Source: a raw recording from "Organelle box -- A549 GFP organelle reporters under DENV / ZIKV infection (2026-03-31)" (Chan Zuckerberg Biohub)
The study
Live human A549 lung adenocarcinoma cells, each well carrying one GFP-tagged organelle marker, were imaged in 3D on a spinning-disk confocal in two uninfected wells, a Dengue-infected well and a Zika-infected well. The collection allows organelles and cell shape to be compared across these conditions.

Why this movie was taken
It is one field of many (17 uninfected, 9 Dengue, 9 Zika with this marker), from uninfected control well A2; it was not chosen for what it shows and may be uneventful. Left: GFP-tagged TOMM20, marking the mitochondrial outer membrane, as a maximum projection that may not span the cells' whole depth (gamma 0.7, fixed contrast; the brightest parts can saturate). Right: label-free phase of the same field, one plane, reconstructed from brightfield. 0.352 µm per pixel. Only 4 frames, at 0, 6, 12 and 18 h after the first, so cells can move, divide or detach unseen between frames. Filming began a few hours after virus was added to the infected wells; this well is a control. There is no correction for bleaching, drift or focus. Fields of one well may overlap and are not independent replicates.

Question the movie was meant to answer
Without virus, what do the mitochondrial signal and the cells' number, shape and arrangement look like over 18 h, as a baseline for the infected wells?

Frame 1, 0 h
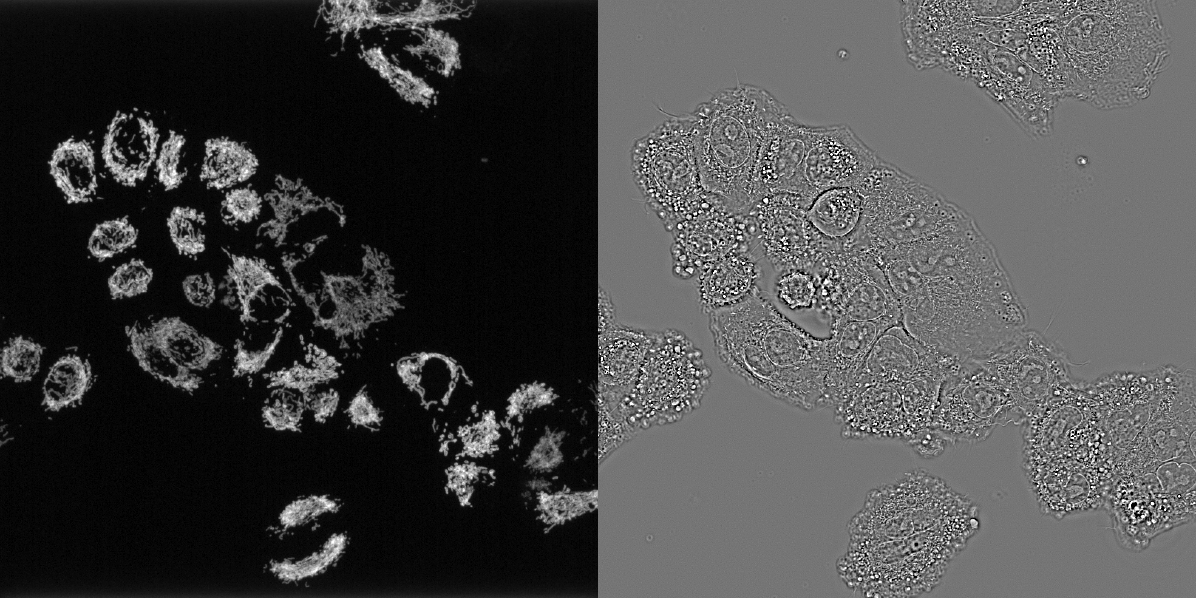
These A549 cells, an alveolar type II-like carcinoma line, grow as cohesive epithelial islands. TOMM20 is a receptor of the outer-membrane complex that admits nuclear-encoded proteins into mitochondria, so its GFP tag outlines a network that is constantly reshaped by fusion, fission and transport along microtubules. In other work, Dengue and Zika have been reported to shift this balance, toward elongation or fragmentation depending on virus and cell type [PMC4696832, PMC7785723]. This uninfected well shows how much networks and islands vary without virus.

At the start the cells form several islands covering about half the substrate, leaving room to spread and divide. Most keep their mitochondria as dense rings or crescents around a signal-poor nucleus, with threads and short rods both resolved, so neither wholesale fragmentation nor hyperfusion prevails. Tag level differs strongly between cells: broad, flat cells along one flank of the central island carry a dimmer, more open network, with at least two nuclei in the lower dim region, and a flat cell of the upper island is almost without TOMM20 signal, probably because it hardly expresses the tag. The isolated cell body below holds two elongated nuclei side by side, with mitochondria on their outer faces, so it is a recently divided pair or a binucleate cell. Many cells are packed or fringed with refractile beads, possibly lipid droplets, lamellar bodies or surface blebs, which phase alone cannot identify. Inside the island, one smooth, rounded cell with compact mitochondria may be preparing to divide; a smaller, granular round cell in a gap could be dividing, loosely attached or dying.

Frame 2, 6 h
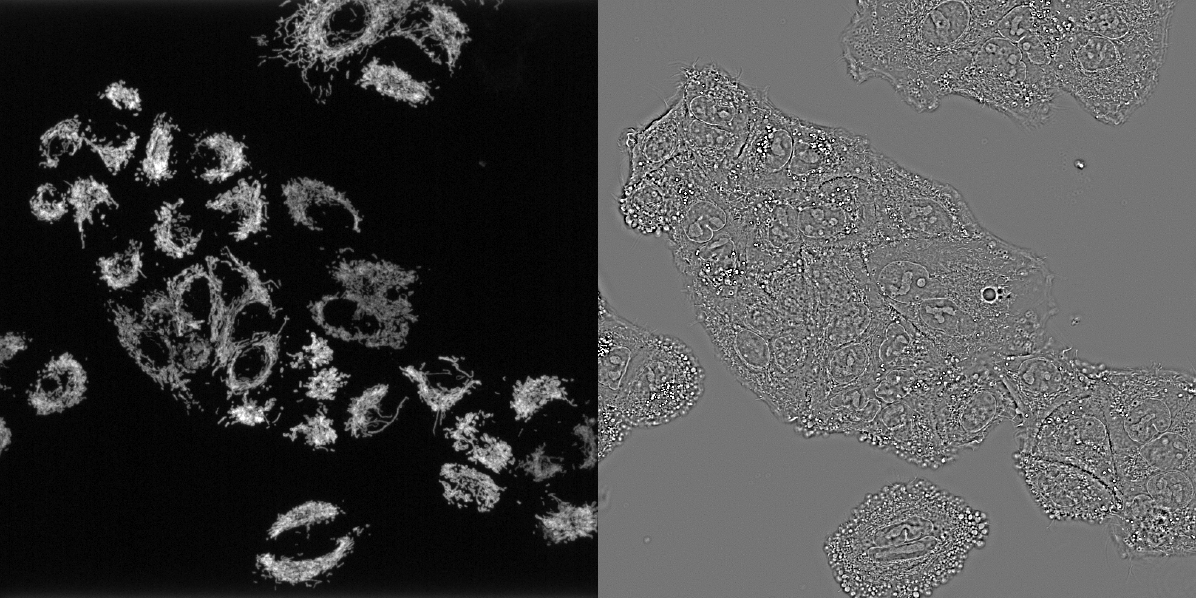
The central island is closing its gap and rearranging as a connected sheet. Cells now cover the bare patch it enclosed, with no round cell left there, so the granular one may have reattached and spread, moved or been lost. Spreading and crawling by neighbours, as in other epithelia, probably sealed the gap. Where it was, TOMM20 now outlines long bundled threads curving around large nuclei, consistent with mitochondria being drawn out along microtubules as cells flatten.

A cell near the island's upper tip has probably divided: in place of one large nucleus ringed by mitochondria, two flatter nuclei lie pressed together, each with a mitochondrial mass on its outer side, as sister cells would share one network. The smooth rounded cell has respread beside the same neighbour, with one crescent, so it shows no clear sign of having divided. The upper dim flank cell has gathered its network into a crescent, whereas the lower dim network still covers about 900 µm² and now wraps one of two large nuclei within a single flat outline, suggesting a binucleate cell. The isolated body below still has two parallel nuclei between its two crescents. Cell cover has risen from about 47 to 55% and TOMM20 area in step, so uninfected networks change shape substantially within 6 h without uniform fragmentation or elongation.

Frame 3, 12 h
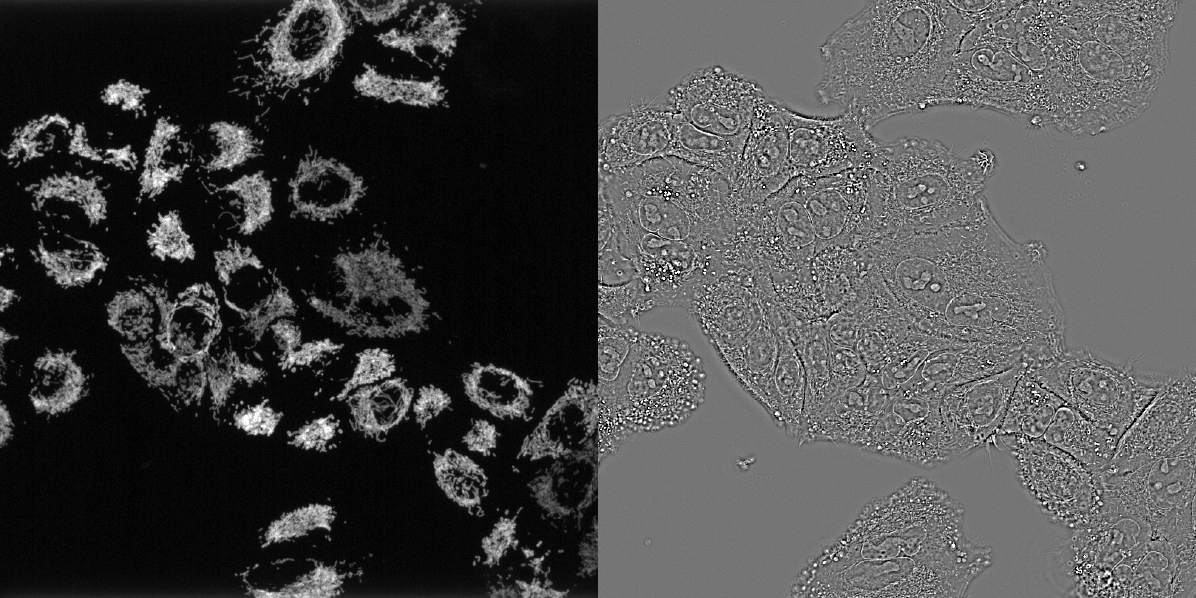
The islands are now merging: the central island's upper margin has met its neighbour across a narrow bridge, and its left side has spread to the field edge. Both sides contribute, for the upper island's leading cell has carried its nucleus roughly 14 µm further along the closing side since 6 h. Lamellipodial crawling and new cell-cell junctions probably drive this. Division probably adds cells too: on the island's lower right, two small neighbours lie with their nuclei almost touching and mitochondria on the outer sides, where one cell lay before. No cell is rounded or clearly in mitosis; small knobs without TOMM20 on the flat flank margin look like ruffled or loosely attached material.

Mitochondria follow these local shape changes. In the former gap, the long parallel TOMM20 bundles have largely given way to smaller, differently oriented networks and short rods, although one cell keeps threads arched around its nucleus. Crowding or cell exchange could explain this as well as fission. On the flank, the upper dim crescent has become a nearly complete perinuclear ring, while the cell below keeps its two large nuclei and a network of unchanged area, about 900 µm², now rearranged around them.

The lower isolated body has become more angular and shifted toward the field edge, still with two nuclei flanked by two mitochondrial masses, whereas the granular cell at left has barely changed.

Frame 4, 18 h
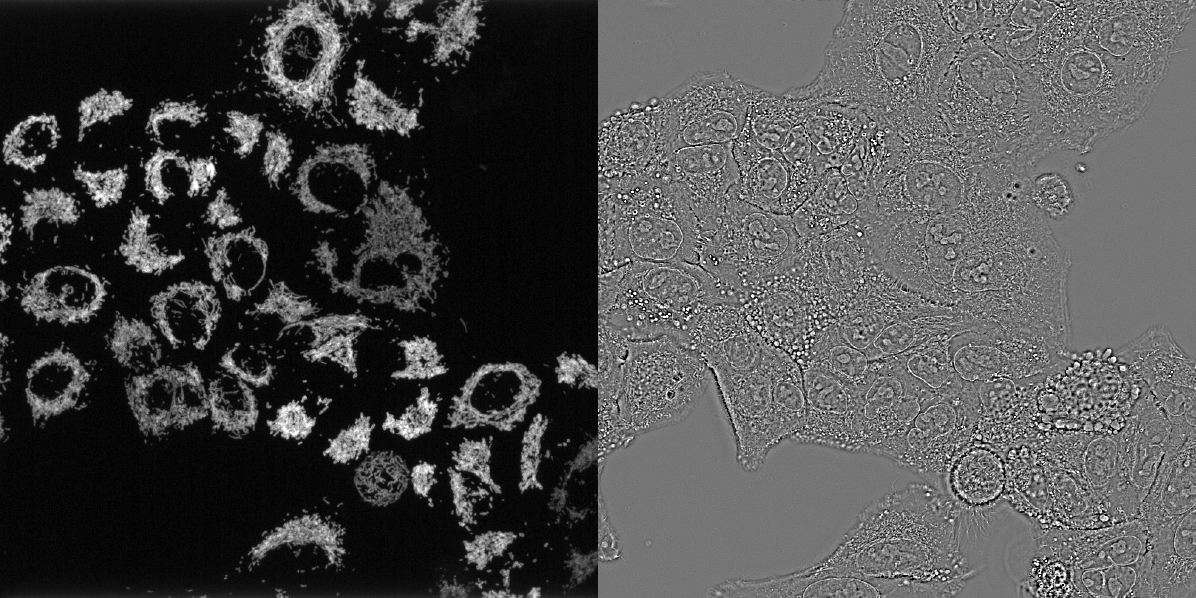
The islands are now largely one sheet, covering about 72% of the field. The 12 h bridge to the upper island has broadened into a wide contact, and the granular cell at left has flattened and touches the central island, leaving a thin seam above the contact and an open wedge below. The isolated pair below has stretched toward the sheet, and a visible border now separates its two nuclei, which favours two cells. Crawling and new adhesions probably drive this.

On the lower margin, a smooth, sharply spherical cell about 18 µm across holds fine retraction fibres to the substrate, and its dim mitochondria, short curved threads and rods, are dispersed throughout rather than gathered around a nucleus. This fits mitosis, when CDK1 phosphorylation of Drp1 is known to promote mitochondrial fission for partitioning [PMC8595210], but no chromosomes are resolved, and threads overlapping in projection hide whether these are fragments. On the right, a cell that was flat at 12 h is now covered in coarse refractile beads, through blebbing or droplet accumulation, yet keeps a ring of threads, so its mitochondria have not visibly fragmented. A rough round cell off the flank has no detectable TOMM20; it may be dying, outside the projection or lacking the tag, like the nearly signal-free flat cells above.

Elsewhere networks keep remodelling: the crowded former gap has more separate rings, long parallel threads mark a cell nearby, and the dim flank network surrounds one large nucleus and its smaller lobe while the second nucleus lies beside it, still probably one binucleate cell. No field-wide fragmentation appears.

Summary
A549 cells form adherent epithelial islands. Their mitochondria, outlined by TOMM20, are shaped by fusion, fission and microtubule transport, and by the room each cell has. At 0 h the islands were separate and most cells held compact perinuclear networks. By 6 h the central island had closed its internal gap, and cells there carried long threads curved around their nuclei. By 12 h it had met the upper island across a narrow bridge, and the threads had largely given way to smaller networks. By 18 h the bridge was broad and the left granular cell had joined the sheet. Crawling, spreading and new adhesions probably drove this closure. Cell cover rose steadily, from about 47 to 55, 63 and 72% of the field, and visible nuclei from roughly 35 to at least 50. Abutting nuclei with mitochondria on their outer sides, replacing single cells at the upper tip by 6 h and the lower right by 12 h, are best explained by division, although entry from outside contributes an unknown share. TOMM20 area rose in step, from 13 to 20% of the field, and signal brightness within mitochondria stayed the same. One probable mitotic cell, at 18 h, had its mitochondria dispersed throughout. Elsewhere rings, crescents and branching networks coexisted, without a common shift toward fragmentation or elongation.

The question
Largely, for this field. The baseline range is mostly perinuclear rings, crescents and clumps, with open or threaded networks in some flat cells. TOMM20 occupies a steady 28 to 29% of the cell-covered area, so more signal here reflects more cell cover, not brighter mitochondria. Two other uninfected fields, one from the same well and one from another, also filled in (48 to 75% and 59 to 85% cover) with TOMM20 at 26 to 32% of it. Tag level differs markedly between neighbours, down to flat upper-island cells with almost none, so low signal in an infected cell would not by itself show mitochondrial loss. Rounding was sporadic: two cells at 0 h, none clearly at 6 or 12 h, two at 18 h. Division and death rates, and the lifetime of any mitochondrial shape, cannot be obtained from 6 h intervals. Control fields alone cannot establish a viral effect; the infected fields are needed.

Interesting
1. The dim flank cells stayed dimmer than their neighbours at every time point while their networks reorganised, and flat cells of the upper island stayed almost without signal. Uneven tag expression is the likeliest cause of the near-absence; thinner cells or fewer mitochondria could add to the dimness. Comparing endogenous TOMM20, a matrix marker and full-depth volume would separate them. Two large nuclei share one flat outline in the lower dim cell from at least 6 h; a DNA and membrane stain would test whether it is binucleate.

2. The left granular cell lost much of its beaded margin by 18 h, when it met the sheet, while a flat cell at right became covered in beads between 12 and 18 h; both kept a perinuclear mitochondrial ring. Beading thus seems to come and go without dispersing mitochondria, and a similarly beaded cell appears in another uninfected well, so it is not by itself a sign of infection. Blebs or droplets could form the beads. Lipid-droplet, lamellar-body and membrane dyes with faster imaging would test it.

3. The spherical 18 h cell combined retraction fibres with dispersed, dim mitochondria. Mitosis is likely but unconfirmed, and projection hides whether the threads are fragments. A chromosome marker and 3D imaging every few minutes would settle both, and Drp1 inhibition would test whether dispersal depends on fission.

